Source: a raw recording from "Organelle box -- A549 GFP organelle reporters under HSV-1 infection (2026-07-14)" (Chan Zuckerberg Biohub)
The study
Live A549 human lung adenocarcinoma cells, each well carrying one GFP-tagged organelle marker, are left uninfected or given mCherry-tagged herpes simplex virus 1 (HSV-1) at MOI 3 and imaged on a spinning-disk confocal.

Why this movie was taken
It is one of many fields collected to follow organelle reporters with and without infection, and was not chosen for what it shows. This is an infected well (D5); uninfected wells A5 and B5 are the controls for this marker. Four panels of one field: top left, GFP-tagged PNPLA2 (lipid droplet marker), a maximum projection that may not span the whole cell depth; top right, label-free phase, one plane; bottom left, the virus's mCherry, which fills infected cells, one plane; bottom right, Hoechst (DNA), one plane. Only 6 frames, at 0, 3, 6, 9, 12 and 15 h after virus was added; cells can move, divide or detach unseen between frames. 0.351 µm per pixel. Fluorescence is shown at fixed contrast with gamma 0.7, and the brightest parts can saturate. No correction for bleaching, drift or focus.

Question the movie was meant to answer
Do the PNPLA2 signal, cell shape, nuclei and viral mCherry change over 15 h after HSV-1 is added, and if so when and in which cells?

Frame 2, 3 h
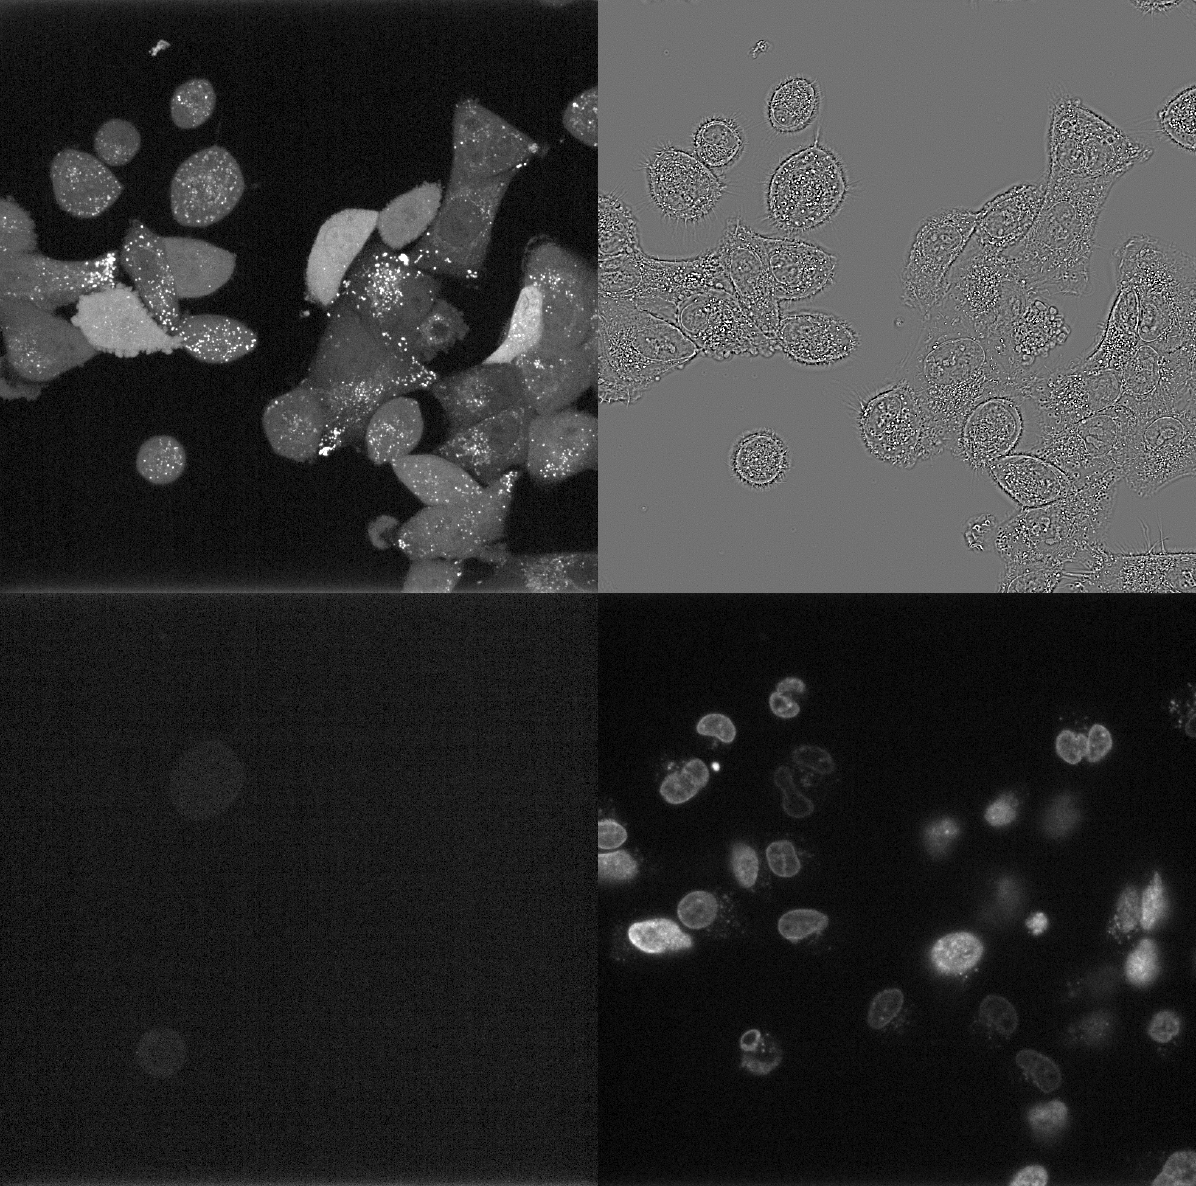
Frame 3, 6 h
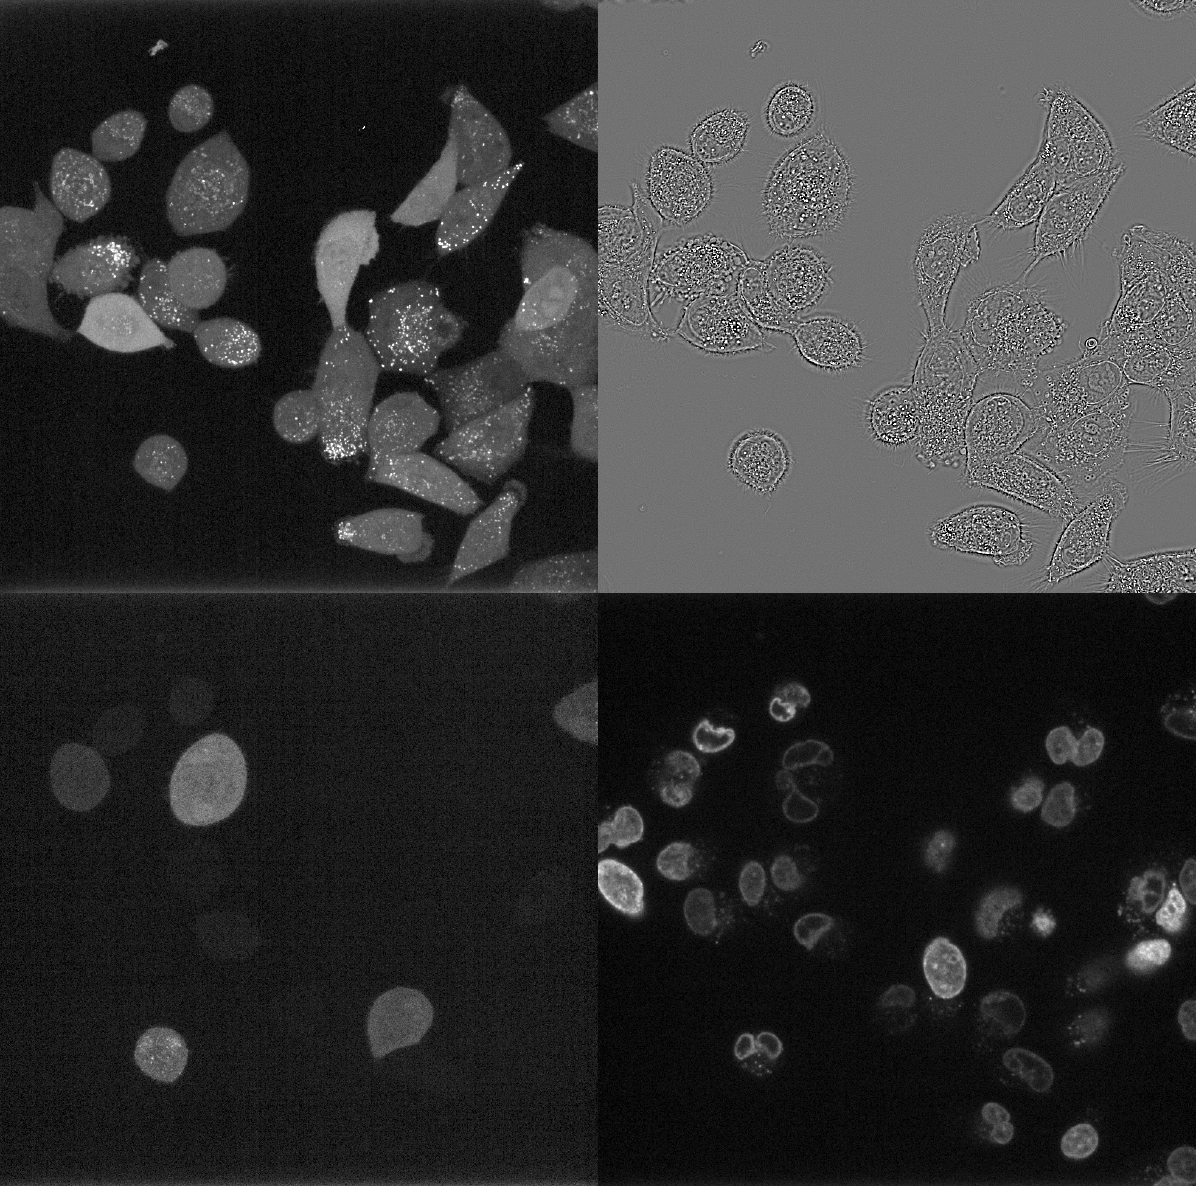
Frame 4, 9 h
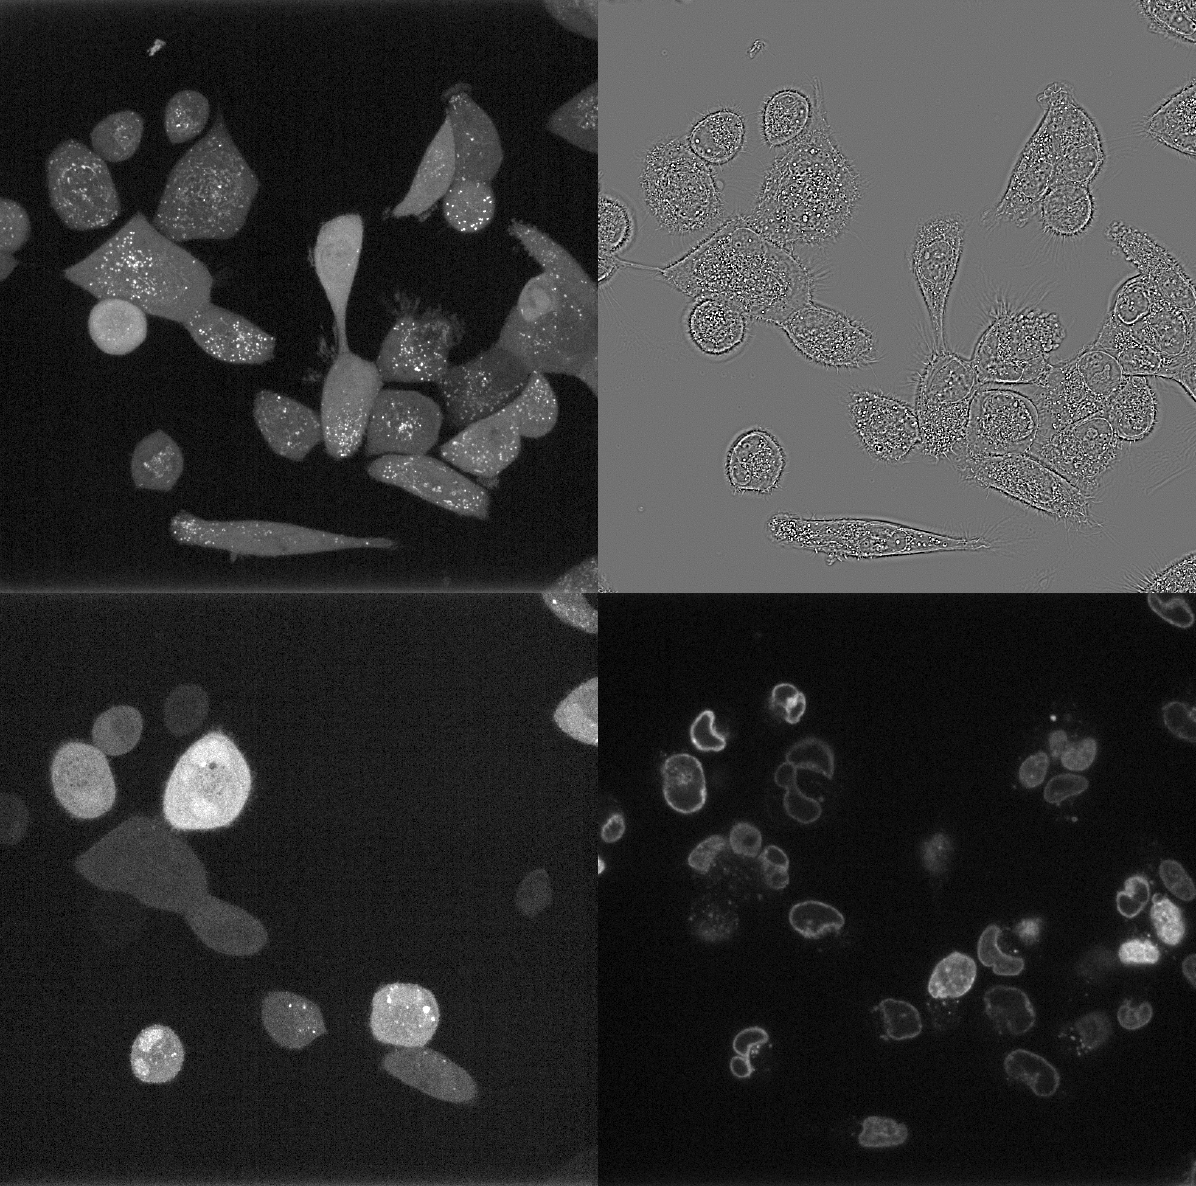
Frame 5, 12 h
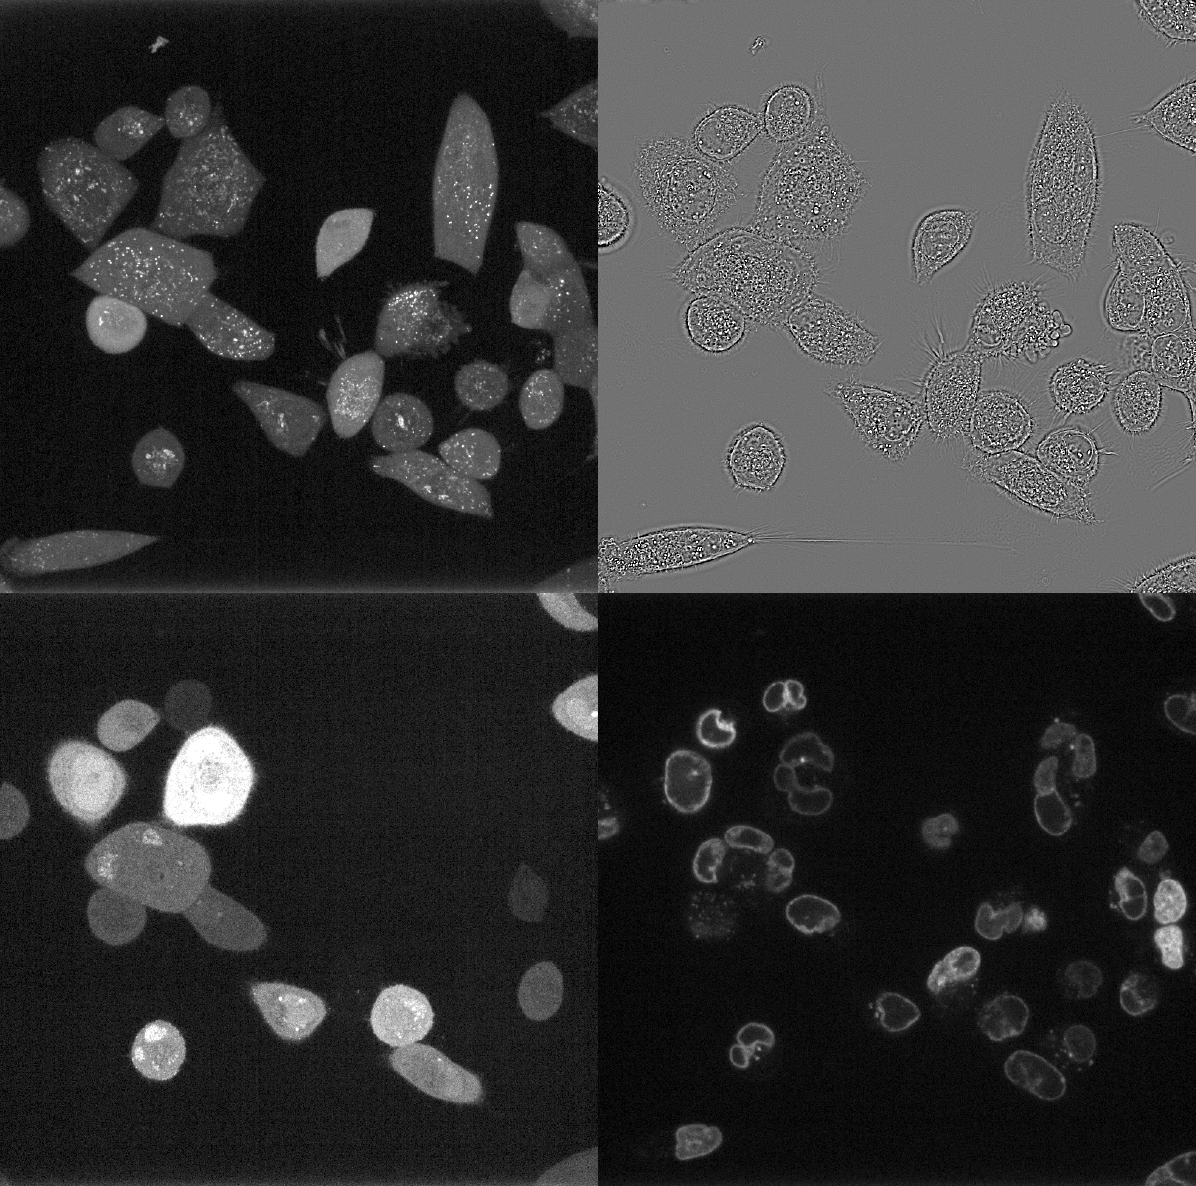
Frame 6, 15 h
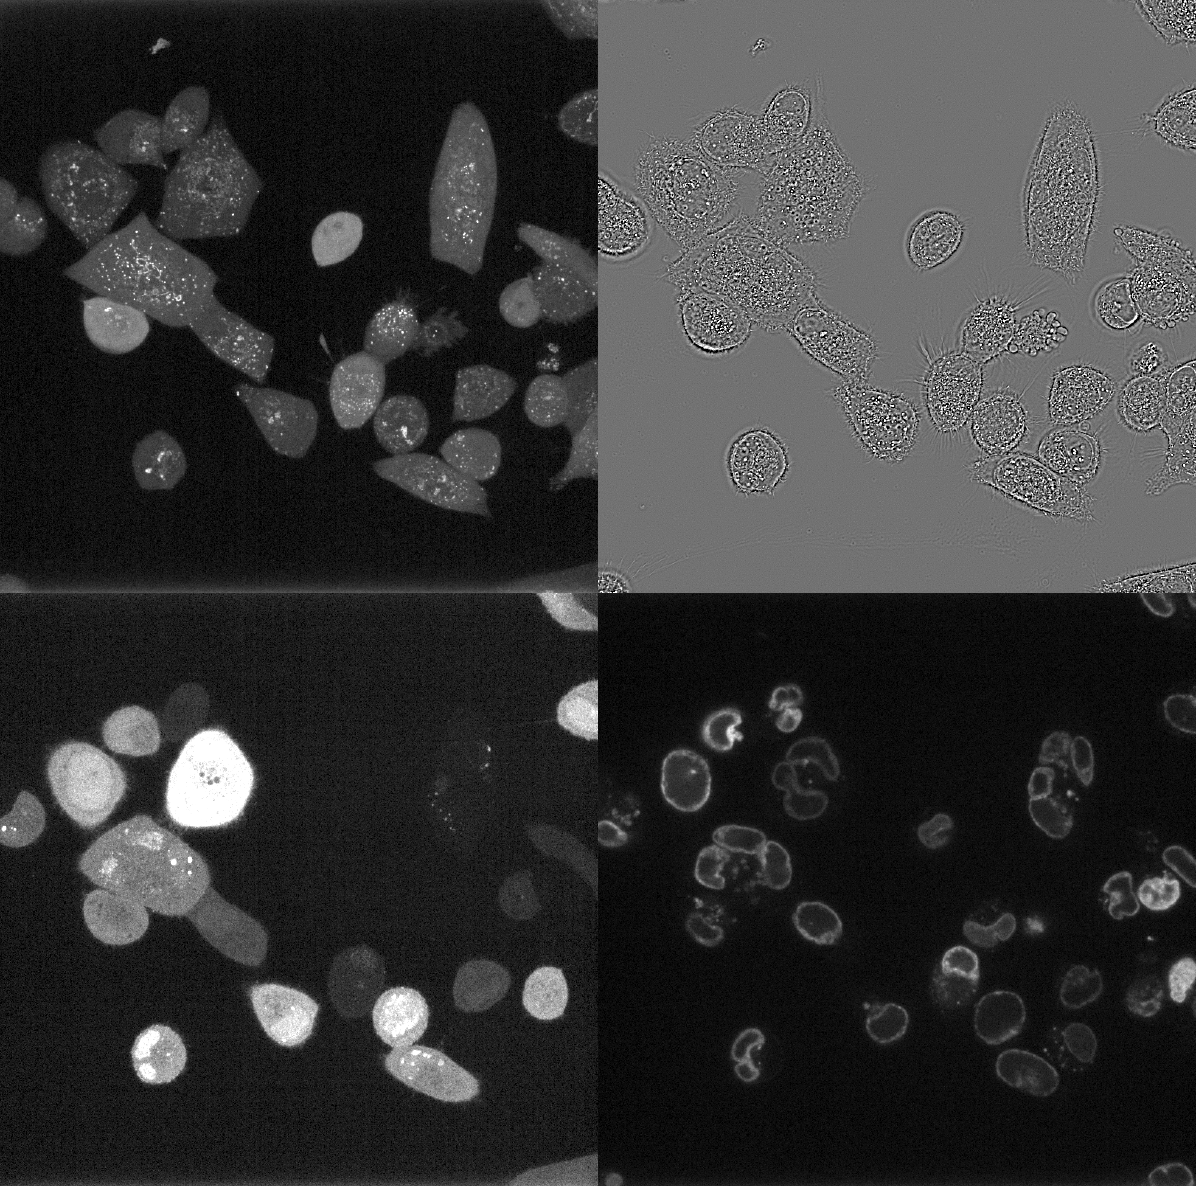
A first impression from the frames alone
Nuclei that seem to share one cytoplasm acquire nuclear mCherry patches at different times. Seen: mCherry is level at 9 h; at 12 h bright patches lie at two nuclei, and the third gains foci only by 15 h, although all three sit in the same body. The 15 h signal also mixes irregular patches with compact round foci, which may be different structures. Inference: if the cytoplasm is shared, viral protein is equally available to every nucleus, so the delay points to something local, such as genome delivery or replication within each nucleus. The third nucleus may have been uninfected at fusion and seeded later. A natural syncytium of this kind separates nuclear from cytoplasmic control of infection.

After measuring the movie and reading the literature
Three nuclei, one cell body, unequal viral patches
In one herpes-infected body that seems to hold three nuclei in one cytoplasm, two nuclei had concentrated the viral red signal by 12 hours and the third mostly did so by 15 hours; the third already looked infected at 9 hours, so it was probably not seeded late, but a shift of the imaged plane could also explain the delay.

The tests this claim most needs cannot be run: z-stacks of both channels, a membrane or photobleaching test of continuity, and a label for viral genomes. The lag is clear in one nucleus of one body, out of three multi-nucleus bodies examined.

During HSV-1 infection, viral replication pushes host chromatin to the nuclear edge, leaving Hoechst-dark space (established; abstracts). The first reader saw three nuclei in one body acquire mCherry patches at different times and proposed that the last was uninfected at fusion and seeded later.

The staggering is in the pixels. At 12 h the left and top nuclei held about twice the cytoplasmic mCherry (1.94 and 1.98), while the right nucleus stood at 1.13 and 1.07 in its two lobes. By 15 h it reached 1.35 and 1.32 with saturated foci. One small focus was already there at 12 h.

A shared cytoplasm is plausible but inferred. Three cells stood there at 6 h; from 9 h one body showed near-level GFP and mCherry and no visible boundary.

The late-seeding cause is not supported. At 9 h the right nucleus already had the largest Hoechst-dark fraction of the three in all nine threshold settings. A fraction above 0.2 was found in 1 of 273 uninfected nucleus counts, against 27 of 76 in infected fields at 9 h. So it already looked infected. Its nearest 6 h precursor had a hint of mCherry, too weak to rely on (z 1.7).

Evidence against my reading must be weighed. At 12 h, exactly when its mCherry lagged, the right nucleus was also the least cleared of the three, and by centre/rim ratio it only tied with the top nucleus at 9 h. Clearing and mCherry were therefore not cleanly out of order. Apparent clearing that falls from 9 to 12 h, in a nucleus changing from two-lobed to whole, is what a moved or tilted optical plane could give. Both channels are single slices and the record does not say they coincide.

Hoechst-hollow nuclei often lack mCherry enrichment: 12 of 32 had it at 12 h, and no solid nucleus did. So mCherry patches need not time genome arrival. What the mCherry is fused to is not recorded.

The two other bodies did not show a clear lag. In C_5_3 both nuclei were patched at 12 h. In D_5_12 both had foci at 12 h and patches at 15 h, with a milder 12 h difference (0.99 and 1.36).

The nearest paper opened, PMC5671993, reports onset differing by more than 3 h between separate cells. What remains new is one example between nuclei of an apparent syncytium. I favour late fusion of cells at different stages (about 40%), with plane sampling next (about 30%).

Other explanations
1. Single-plane sampling or tilt: about 30%. For: the right nucleus looked two-lobed at 9 and 12 h and whole at 15 h, and its apparent clearing fell from 9 to 12 h in most threshold settings, as a moved plane could give. Against: a Hoechst-dark interior was still in the slice at 12 h with mCherry only 1.04-1.13 times cytoplasm. Whether the two slices coincide is not stated.
2. Third nucleus uninfected at fusion and seeded later (first reader): about 12%. For: last mCherry patch; least cleared at 12 h. Against: hollow at 9 h, in a form nearly absent from uninfected nuclei.
3. Apposed or overlapping cells, no shared cytoplasm: about 12%. For: three cells at 6 h, no membrane marker. Against: level GFP and mCherry, no boundary in phase.
4. Its 9 h hollow was a nucleolus, fold or invagination: about 6%. For: two-lobed shape. Against: 1 of 273 uninfected nucleus counts.

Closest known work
Nearest opened: PMC5671993 (keyword passages): HSV-1 mCherry time-lapse with Hoechst; onset varies by more than 3 h between separate cells at MOI 5. Same: asynchrony of similar size. Differs: per cell, mCherry-NLS. Left as new: only one example of a lag between nuclei in an apparently shared cytoplasm.
PMC6546242 (opened): replication compartments mostly start from single genomes and differ within one nucleus; not syncytia.
PMC7948757 (opened): staging of single infected cells; host chromatin displaced to the periphery; not per nucleus in a syncytium.
PMC3432071 (keyword passages): capsid protein VP26 needs VP5 plus preVP22a or VP19c to enter nuclei, and badly tagged VP26 aggregates there; a lead only, the tag here is unknown.
PMC6832731, PMC5378911 (abstracts only): chromatin marginalisation as compartments grow.
Seven HSV or multinucleate searches and one on other viruses found no per-nucleus timing in an HSV-1 syncytium; that is a limited search.

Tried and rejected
Not possible here: z-stacks of mCherry and Hoechst, membrane or photobleaching test, viral genome or ICP8 label, nucleus identity across the 6-9 h gap. Run after the first report: threshold robustness of Hoechst clearing (supports a 9 h lead, goes against it at 12 h; the 15 h thr 60 setting and a rim-sharpness test did not run because the script stopped), a second uninfected movie and hollow counts, D_5_12 by hand disks.
Raw-data handling: mCherry and Hoechst are single slices, not projections or averages, so slice position could have produced the lag; only GFP is projected, so level GFP could hide a boundary. Three-hour sampling could hide shorter lags and makes order coarse. Gamma was undone and the split remains. Saturation affects only the 15 h foci (255); the 12 h maximum is 175. Drift: GFP shift at most 0.2 px. Automatic segmentation failed on D_5_12. Body-area readout in a check merged neighbours and was not used.

